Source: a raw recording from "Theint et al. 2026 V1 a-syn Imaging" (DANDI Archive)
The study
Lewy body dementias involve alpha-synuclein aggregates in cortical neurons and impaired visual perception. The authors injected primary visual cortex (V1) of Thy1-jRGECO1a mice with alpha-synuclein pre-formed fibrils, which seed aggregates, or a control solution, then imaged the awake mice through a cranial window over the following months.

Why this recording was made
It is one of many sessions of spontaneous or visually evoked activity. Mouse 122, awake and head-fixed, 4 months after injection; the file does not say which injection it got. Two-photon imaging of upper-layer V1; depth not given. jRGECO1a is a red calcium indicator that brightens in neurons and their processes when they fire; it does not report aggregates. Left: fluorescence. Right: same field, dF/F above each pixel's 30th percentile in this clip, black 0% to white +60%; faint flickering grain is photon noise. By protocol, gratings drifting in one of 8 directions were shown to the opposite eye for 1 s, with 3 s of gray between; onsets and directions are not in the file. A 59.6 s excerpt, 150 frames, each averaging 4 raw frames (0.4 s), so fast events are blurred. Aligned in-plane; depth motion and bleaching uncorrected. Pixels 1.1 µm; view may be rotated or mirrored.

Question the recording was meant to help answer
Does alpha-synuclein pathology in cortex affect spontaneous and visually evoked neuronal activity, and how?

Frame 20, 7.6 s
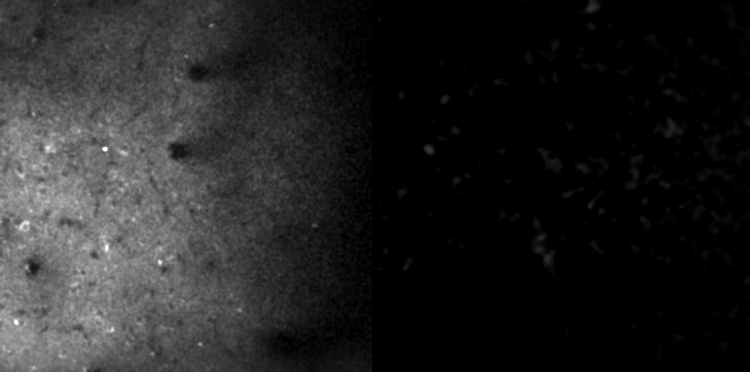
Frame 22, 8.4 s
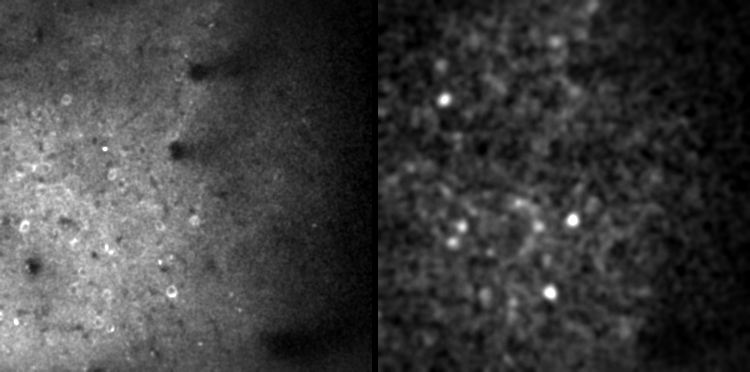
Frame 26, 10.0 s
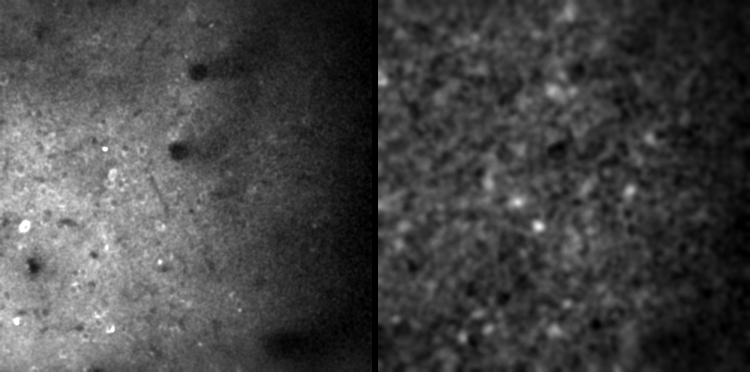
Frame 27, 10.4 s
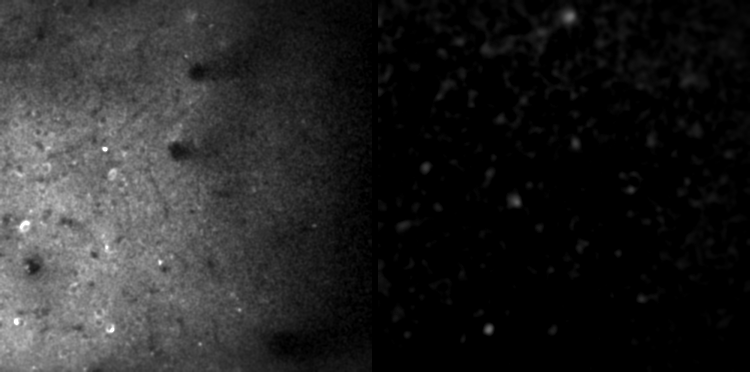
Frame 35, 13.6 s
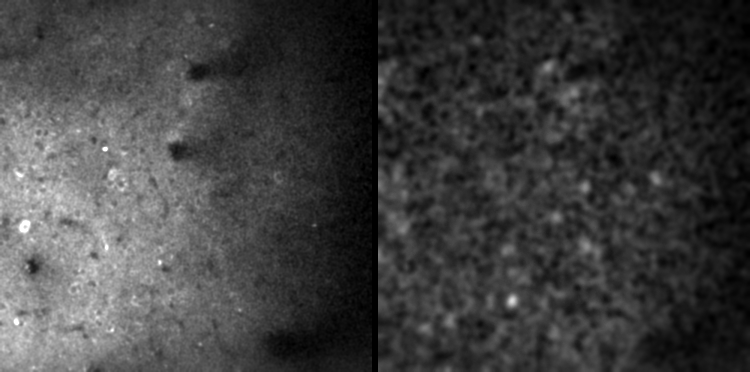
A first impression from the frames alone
The same groups of neurons seem to return after about 32 s, the length of eight 4 s grating cycles. Seen: the central cell that fires at 0.8-3.2 s is the long-active cell of 32.4-34.8 s. The 1.6 and 34.0 s frames also share a lower central site and an edge site. Three weak sites left after the fall at 10.4 s reappear at the same places at 42.4 s, exactly 32.0 s later. The vessel-side cell and a lower soma stand out together at 25.6 s and again at 57.6 s, and the upper soma of 26.4-26.8 s is bright at 57.6-58.4 s. Known: eight directions with a 4 s period make 32 s. Inference: if directions came in a fixed order, each would recur every 32 s, so the unknown stimulus sequence might be recoverable from the cells. The notes report a 4 s cycle and changing cells, but not this longer repeat. Caution: I found the matches by searching. Several of these cells also fire at other times, and other 32 s pairs do not match (8.4 with 40.4-40.8 s; 23.6 s active but 55.6 s silent; 16.8 with 48.8-49.2 s).

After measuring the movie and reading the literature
Visual neuron groups return every eight grating trials
In four of five recordings of mice watching moving stripes (one of the four weak), which neurons respond on one trial tends to be repeated eight trials (32 s) later rather than seven or nine, which suggests, without a stimulus log to confirm it, that the eight stripe directions were shown in a fixed repeating order.

The test that would settle this, comparison with the stimulus log, could not be run, and the source paper's Methods could not be read. What follows is evidence from the cells alone.

Neurons in mouse primary visual cortex tend to prefer certain grating directions (established knowledge). If eight directions are shown in a fixed cycle, one every 4 s, the same subset should answer again after 32 s. The first reader thought this was visible, while warning that the matches had been found by searching.

Most of the named cells hold up. The vessel-side cell and the lower soma rise together at 25.6 and 57.6 s, and a third soma joins both times. The central and lower-central cells are active near 2 s and 34 s. The edge cell does not repeat, and the weak sites at 10.4 and 42.4 s are close to noise.

A blind test is stronger. I found active cells automatically, removed local surround, global signal and the average 4 s cycle, and compared whole-trial patterns. Four of five grating movies show more similarity at eight trials than at seven or nine, one weakly; 25 of 28 eight-apart pairs in those four exceed the movie's median pair, and 37 of 276 cells pass individually against about 14 expected. All five grating movies together give p about 0.0003. The result survives removing or changing my baseline filter and is nearly absent from background points.

Several results point the other way. In the main movie twelve trials apart scores higher still, from three pairs. One replicating movie is marginal. Frame-by-frame correlation is weak. The fifth grating movie and the black-screen movie show nothing, but simulated moderate effects there are detected in at most 7% of runs, so these are poor controls.

The best explanation is a fixed, repeating order driving ordinary tuned neurons. Reshuffled blocks of eight are disfavoured at every block boundary and by simulation. That direction is the repeating variable is inferred. Which direction each trial showed is not recovered: no consistent half-cycle match and no common order between movies were found.

The excerpt leaves fewer than two cycles per movie; frame averaging blurs events but cannot make one set of cells recur. Nearest opened work, PMC9981605, studies V1 tuning under known predictable and random orders. What is left as new is a property of this dataset: repeats can probably be aligned without logs, and, if the order was fixed, direction is confounded with position in the sequence and with the preceding grating. It says nothing about alpha-synuclein.

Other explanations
1. Coincidence plus selection of matches (about 6%). For: matches were found by searching, main alone is p 0.002-0.04, and its 12-trial lag is higher. Against: the lag was fixed before the other movies were tested, and all five grating movies jointly give p about 0.0003.
2. Directions reshuffled within each block of eight (about 3%). Predicts a broad hump, not a spike at 8; disfavoured at all eight block boundaries and by simulation.
3. Spontaneous ensemble recurrence, arousal or another repeating non-visual event near 32 s (about 2%). Against: no 32 s repeat in whole-field brightness and locking to exactly eight trials in three mice. The black-screen null counts little, because the test has low power there. No running or pupil data.
4. Processing artefact (about 1%). In-plane shifts are 1-3 raw pixels in the positive movies. Averaging 4 raw frames makes a 4 s trial exactly 10 frames but cannot copy one set of cells 32 s later. My 30 s baseline filter was the obvious suspect: without it, or at 10, 20 or 40 s, the result holds. Excerpting to 60 s limits pairs to 7 per movie and makes the main movie's 12-trial value unreliable. AVI compression was not tested; background points show almost nothing.
5. Learned sequence anticipation: not needed, not tested.

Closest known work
Nearest opened: PMC9981605 (passages), mouse V1 two-photon imaging with gratings in rotating or pseudo-random order; same: tuned responses studied under different stimulus orders; differs: the order is known, and there is no alpha-synuclein. PMC8376248 (opened, passages): evoked V1 ensembles recur within and across days; a single direction, no recovery of order. PMC5519560 (opened, passages): gratings in pseudo-random interleaved order, with single-cell responses highly variable between repeats, like the patchy matches here. PMC8643497 (abstract opening only): cortical dysfunction in an alpha-synuclein mouse. What is left as new is small and specific to this dataset: evidence from the cells that trials eight apart are repeats.

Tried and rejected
Measurements that did not favour the reading: frame-by-frame correlation at 32 s against per-cell shifts is weak (z 1.67 main, about 2 in the replicating movies), with main higher at 48 s. After removal of the 4 s cycle, the frame-level peak lies at 31.6 s in main and other6, 32.4 s in other3, but 37.2 s in other5, where nothing stands out at 32 s. A first 4-frame trial window depended strongly on the assumed trial start (main p 0.001 to 0.95), so it was replaced by whole-trial patterns. Offset-averaged p in other5 is 0.07. Without global-signal removal other5 falls to p 0.07 while main (0.016), other6 and other3 hold. Ranking the trial eight later among six: first in 3, 3, 4 and 2 of 6 in the four movies, but also 3 of 6 in black-screen, so uninformative. At an assumed 3.2 s trial a larger contrast appears at ten trials (0.436), again 32 s. No consistent 16 s peak; no common order across movies. The first simulations were smaller than the observed effect; stronger ones exceed it.

